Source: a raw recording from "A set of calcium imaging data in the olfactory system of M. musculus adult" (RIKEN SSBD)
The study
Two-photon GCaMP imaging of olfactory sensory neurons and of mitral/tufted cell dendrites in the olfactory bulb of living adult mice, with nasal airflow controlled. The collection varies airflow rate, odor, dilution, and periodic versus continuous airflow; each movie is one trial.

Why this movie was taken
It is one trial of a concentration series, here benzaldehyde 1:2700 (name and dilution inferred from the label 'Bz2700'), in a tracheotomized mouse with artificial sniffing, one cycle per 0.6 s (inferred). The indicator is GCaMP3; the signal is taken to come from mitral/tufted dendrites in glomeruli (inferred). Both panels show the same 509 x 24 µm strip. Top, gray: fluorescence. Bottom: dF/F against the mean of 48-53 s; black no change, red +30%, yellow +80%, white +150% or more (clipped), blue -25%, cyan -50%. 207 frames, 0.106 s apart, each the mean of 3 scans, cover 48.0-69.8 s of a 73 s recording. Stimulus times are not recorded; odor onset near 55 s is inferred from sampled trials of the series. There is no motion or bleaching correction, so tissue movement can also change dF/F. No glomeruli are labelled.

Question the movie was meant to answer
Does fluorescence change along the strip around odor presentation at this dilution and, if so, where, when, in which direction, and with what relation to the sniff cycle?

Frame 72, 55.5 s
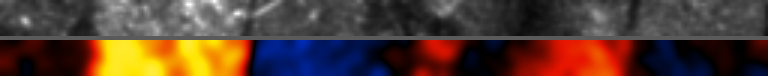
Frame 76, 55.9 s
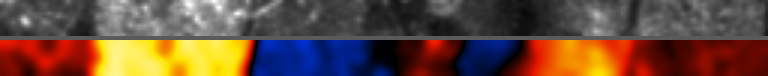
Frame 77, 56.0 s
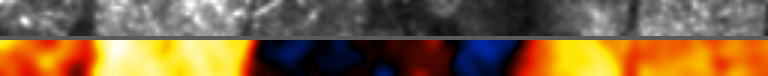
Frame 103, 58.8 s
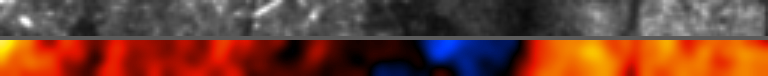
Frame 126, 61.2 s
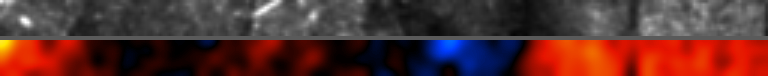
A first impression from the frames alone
The same glomerulus skips one sniff at odor onset and again at offset, while another glomerulus fires each time. Seen: it peaks at 55.1 s, misses the peak expected near 55.6 s (falling to about -15%), and peaks again at 56.2 s. After the 60.9 s peak it misses the one near 61.6 s, falls to about -12% at 61.9 s, and peaks again near 62.2 s. During the first miss the first-activated glomerulus rises; during the second the tufts before the widest gap rise. Inference: the bulb still received drive on both skipped cycles, so a complete pause in airflow is unlikely. Transient inhibition at both edges of the odor would make this compartment a detector of change. A pressure disturbance when the odor valve switches is the main alternative.

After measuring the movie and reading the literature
One glomerulus skips a sniff as odor changes
In one recording, a patch of the mouse smell centre that pulses with every artificial sniff missed one pulse as an odor arrived and nearly missed one as it left; brief suppression by neighbouring patches is the likeliest cause, but a disturbed puff of air when the odor was switched could not be ruled out.

The tests that would decide the cause (repeat trials, weaker dilutions, blank valve switches, a pressure trace, receptor block) could not be run; no other movie was available. What follows is one compartment in one trial.

Before odor, the bright-process compartment pulses with every artificial sniff, period 0.60 s. Of 36 predicted cycles it fails in 2: the one in which odor first arrives and the first in which it is leaving. Cycle amplitude is -3 and +4, against 30.0 ± 5.1 (range 20-40) in the other 34. Motion, saturation, clipping, repeated frames and scan averaging do not explain this.

The two misses differ. At onset fluorescence decays passively and deconvolved drive is zero; at offset a small early drive remains (about 6, against 20 before odor). Recovery after offset is graded: 15, 30, then 44%.

Did the sniff itself fail? At onset the first glomerulus reaches +156% and the right-hand tufts +92%, so air and odor arrived. Yet three of four pulsing sites without sustained odor excitation lose or reduce their pulse. The fourth, px 424-452, rises early and does not decay as usual, so it looks odor-excited and does not prove a normal sniff. At offset px 372-384 pulses within its usual range and px 468-512 rises strongly, though the latter may be release from suppression; all five odor-excited compartments shrink. A complete airflow pause is excluded; a weakened sniff is not.

My best reading, inferred, is that both cycles are concentration edges: sensitive glomeruli suppress this compartment on the first weak odor sniff, and a sniff later its own odor drive wins; after offset, suppression or adaptation outlasts that drive. I give suppression about 50% at onset and this account about 35% for both edges; a valve or pressure disturbance gets about 30%. Against my reading, the earliest glomerulus is nearly silent at offset, and calcium loss cannot separate inhibition from missing input.

The nearest opened paper, PMC11908152, reports glomeruli suppressed at low and excited at high concentration; PMC12236928 reports suppression of later by earlier glomeruli; PMC8059884 finds suppression already in the input. New here is only the single-sniff miss at each edge. "Detector of change" goes beyond the evidence.

Prediction: in weaker benzaldehyde trials of this mouse the compartment should stay suppressed longer; a pressure artefact should recur in every trial, blanks included. The probable source, Iwata et al. 2017, could not be read, so whether it plots this is unknown.

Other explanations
1. Valve or pressure disturbance weakening the mechanical part of the sniff at both switches.
For: both misses fall at odor transitions; three of four non-odor-excited pulsing sites fail at onset; 5 of 5 odor-excited compartments shrink at offset. Strong odor excitation at onset shows that some air arrived but could survive a weaker sniff.
Against: px 372-384 pulses within its usual range at offset, and px 468-512 rises strongly. A complete flow pause is excluded, a weaker sniff is not. About 30%.

2. Sensory-neuron effects: odor antagonism at onset, adaptation after odor.
For: suppression is often present in the glutamatergic input; graded recovery.
Against: adaptation cannot explain the onset miss, and the compartment's drive does not decline during odor. About 12%.

3. Dedicated change detection by transient inhibition at both edges (first reader).
For: only 2 of 36 cycles fail, one at each edge.
Against: the edges differ (complete at onset, residual early drive at offset); one trial. About 8%.

4. Motion, focus, saturation, clipping or frame errors: under 3%.

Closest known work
Nearest: PMC11908152 (passages opened; preprint): mitral/tufted glomeruli of awake mice, including ones suppressed at low and excited at high concentration, explained by intra- and interglomerular inhibition. Same: suppression giving way to excitation. Differs: across separate concentrations, not successive sniffs of one trial; I saw no offset skip in the passages read. Left as new: only the single-sniff miss at each edge of one odor pulse, in one trial.

PMC12236928 (passages opened; preprint): earlier-activated glomeruli, including with BNZ (as abbreviated there), suppress mitral/tufted cells of later glomeruli for more than 180 ms. Differs: within one sniff, optogenetic probing.

PMC8059884 (passages opened): successive inhalations give facilitating, adapting or suppressive glutamate signals; suppression nearly always present in the input. Supports rival 2.

PMC6597857 (passages opened): artificial inhalation; phasic suppression rare at 0.25 Hz.

PMC8578712 (passages opened): MT suppression persists under GABA-B block.

PMC3578271 (passages opened): juxtaglomerular neurons activated at odor offset; not skips.

PMC7378796 (passages opened): sniff-locked activity without odor.

PMC3610170 (passages opened): warns that odor-related activity can only be interpreted with knowledge of sniffing.

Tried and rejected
Peak merely shifted in phase: no shift up to 0.3 s gives amplitude above -3.0 (onset) or 4.5 (offset). Undershoot as separate evidence of inhibition: dropped, since the fall fits passive decay to a sniff-free floor. px 424-452 as proof of a normal sniff at onset: withdrawn, its pulse is early and does not decay normally. Motion, saturation, clipping, repeated frames, single-process effect: rejected. Complete flow pause: rejected, odor responses occur in the onset cycle and other sites rise in the offset cycle. Display processing: averaging three scans to 0.106 s, light smoothing and gamma act equally on all cycles and could not remove two 0.6-s pulses while sparing 34; they blur timing by about 0.1 s and could hide a very brief response. The excerpt contains both edges whole; frames and their neighbours are not repeated. Columns near px 525-535 not used, being too dark for stable dF/F. Another trial: refused.

